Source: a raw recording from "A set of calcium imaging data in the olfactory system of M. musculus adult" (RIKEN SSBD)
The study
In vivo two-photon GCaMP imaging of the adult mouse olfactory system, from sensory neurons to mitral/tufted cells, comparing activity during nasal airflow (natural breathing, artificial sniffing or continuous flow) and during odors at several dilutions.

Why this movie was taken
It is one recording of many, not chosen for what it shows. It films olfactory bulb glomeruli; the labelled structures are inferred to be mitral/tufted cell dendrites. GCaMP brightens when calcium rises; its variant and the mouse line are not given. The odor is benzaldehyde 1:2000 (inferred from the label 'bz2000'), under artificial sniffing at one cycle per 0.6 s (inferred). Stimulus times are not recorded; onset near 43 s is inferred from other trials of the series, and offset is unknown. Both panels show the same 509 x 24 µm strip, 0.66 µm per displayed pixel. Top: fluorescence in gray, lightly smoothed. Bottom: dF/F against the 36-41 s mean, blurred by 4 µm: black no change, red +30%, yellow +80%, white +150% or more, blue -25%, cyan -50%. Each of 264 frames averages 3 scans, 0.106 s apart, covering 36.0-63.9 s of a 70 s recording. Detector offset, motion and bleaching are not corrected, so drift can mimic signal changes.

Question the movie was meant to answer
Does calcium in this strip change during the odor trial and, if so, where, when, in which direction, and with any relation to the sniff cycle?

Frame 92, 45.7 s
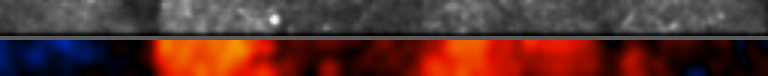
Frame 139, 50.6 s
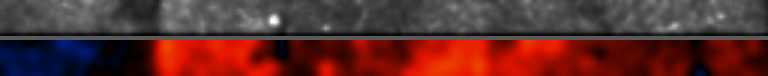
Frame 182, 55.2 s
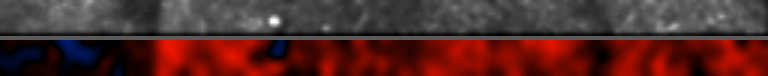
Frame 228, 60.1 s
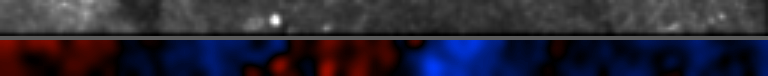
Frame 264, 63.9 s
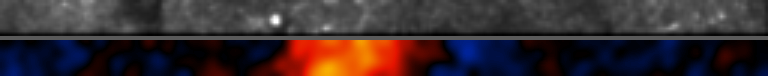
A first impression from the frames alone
The first-responding territory re-ignites alone, several seconds after the main response ends. Frames: this lobe was first to rise at 43.2-43.3 s, then stayed weak. It was near baseline at 55.8-58.3 s and climbed sniff by sniff from about 59-60 s to about 40% at 62-63.9 s, within nearly its original borders. Neighbours stayed near or below their means. The late peak exceeds its first odor peak of about 30%. Established: odor offset can cause rebound after inhibition, and high-affinity receptor inputs can be depressed or blocked at high concentration and recover during washout. Inference: either could give this start-and-end pattern; so could a spontaneous burst or an unrecorded stimulus. A smaller rise after airflow alone, noted in another trial, favours a circuit or airflow rebound.

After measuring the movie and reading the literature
One smell-map unit reactivates seconds after odor ends
In one odor recording from a mouse olfactory bulb, the patch of presumed output-neuron dendrites that responded first fell silent when the odor response ended, then about four seconds later lit up again, brighter than before and in step with the sniff rhythm; why it did so is untested.

Whether the end of the odor caused this event cannot be tested here: there is one odor trial, no stimulus log and no odor-tail trace. What follows is a firm observation with an uncertain cause.

In that trial, one territory of labelled dendrites about 73 µm wide was the first to brighten (43.2 s, one frame ahead of its neighbor), peaked at +47%, then settled to a modest response while neighbors rose further. Near 55 s the responses collapsed. For the next four seconds the territory lay 4% below baseline and lost even the small sniff ripple that it had shown before the odor. From 59.2 s it climbed sniff by sniff to about +60%, with peaks of 70%, and was still high when the movie ends. In an unselected scan of 63 column bins, the only bins above +20% after 57 s were the 10 contiguous bins of this territory. The neighbor to the right stayed below baseline but recovered in parallel.

The event is real. It fills nearly the same borders, shows the same fine dendritic pattern as the first response (0.85; 0.72 without the broad profile) and follows the 1.67 Hz sniff rhythm. Measured drift, focus, saturation and scan averaging do not explain it. The first reader was right about place, order and timing, and underestimated both peaks.

The airflow-only trial helps less than it first seemed. The same columns rise to +11% after airflow offset, but without a silent gap, five times more weakly, and with a different fine map (0.22). It may be another event.

I favor post-stimulus suppression that lifts and overshoots, so that ordinary sniff-driven input is amplified. The shared loss of ripple and shared recovery of the neighbor fit. Simple rebound from inhibition does not, because the unit was excited during the odor. The odor-like map and phase keep recovery of a sensitive receptor input during washout alive; a stray puff or spontaneous burst also remains.

Post-odor activity lasting seconds is established in mouse glomerular dendrites (PMC13066794), where units active during odor tend to be suppressed afterwards and others become active. The suppressed neighbor fits; a leading unit that falls silent and returns was not described in the passages I read. The probable source paper could not be read. I class this as an unusual single-trial case of a known kind, worth repeating with logged stimuli, longer recordings and sensory-axon imaging.

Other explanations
1. Sensory recovery during washout (adapted or blocked high-affinity input recovering while traces remain; about 20%). For: F responds first then weakens; late fine map resembles the odor maps (0.72 first, 0.78 sustained) and not the airflow one (0.22); late phase 252 is nearer the odor phase (260) than baseline (201). Against: F falls with the rest at offset and is silent for 4 s while concentration should be falling; F keeps a sniff-locked odor response, so it is not fully blocked; other territories' phases shift too.

2. Unrecorded second stimulus (valve, residual puff, contaminated line; about 10%). For: the earliest responder is the unit a trace would reach. Against: rise over about 8 sniffs, not one frame; R1 and R2 ripples are near baseline in the gap and late period. Not testable without a log.

3. Spontaneous burst or state change (about 13%). For: one odor trial; only 7 s of baseline seen per trial, and the first 36 s are not in the file. Against: none in those 14 s; starts and stays in the first-responding unit.

4. Artefact of motion, focus, bleaching, detector, averaging or display (under 2%). Against: sharp borders, sniff-locked, neighbors stable, spot within 4%, rigid shift gives about 1%, spot not blurred late. Averaging 3 scans (0.106 s) samples the 0.6 s rhythm adequately.

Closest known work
PMC13066794 (opened) is nearest: mitral/tufted glomerular dendrites in awake Thy1-GCaMP6f mice show OFF responses lasting seconds after 5 s odors; ON and OFF patterns are anticorrelated and largely carried by different glomeruli; release from inhibition is proposed, and a transition from ON excitation to OFF activation or inhibition is mentioned in the discussion. Same: OFF activity and lasting suppression of ON responders, as M shows here. Left as new: the first-responding unit passing through a silent, sniff-uncoupled gap and returning above its first peak, sniff-locked, under artificial sniffing, in one trial.

PMC3578271 (opened in passages): OFF responses in 3% of juxtaglomerular cells and 2% of responding glomerular regions; duration tests tie them to offset. Differs: at offset, and in cells separate from the ON cells.

PMC8059884 (opened in parts): adapting, facilitating and prolonged glutamate signals onto mitral/tufted cells, with weaker inhalation coupling at high concentration. No delayed re-ignition in the parts read.

PMC4585128 (opened in passages): 30 s odor depresses later responses for minutes; opposite in sign to the overshoot.

PMC3610170 (opened in passages): apparent offset responses can come from sniff bursts in awake mice; the steady ripple of R1 and R2 argues against that here.

PMC5960692 (opened in passages): post-odor calcium in fly glomeruli.

Patterson, Lagier and Carleton 2013 is recalled only, not opened.

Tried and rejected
Measurements that went against my reading:
- The airflow rise matches F in extent only; the fine map correlation falls from 0.85 to 0.22 without the broad profile, and other bins also rise. I no longer call it the same event.
- M recovers in parallel with F (0.93), so F is not strictly independent.
- L rises slightly after offset in both trials: z = 5.8 and 4.3.
- Odor-like phase and fine map favor the washout rival.

Rejected:
- Rigid motion: about 1%. Gross defocus: spot not wider late.
- Whole-field gain or bleaching: other territories do not follow to positive values.
- Two independently timed sub-units in F: t50 within about 1 s.
- Phase as proof of odor drive: other phases shift too.
- Airflow stopping at offset: R1 and R2 keep their ripple.

A first motion check failed on a software error and was rerun.

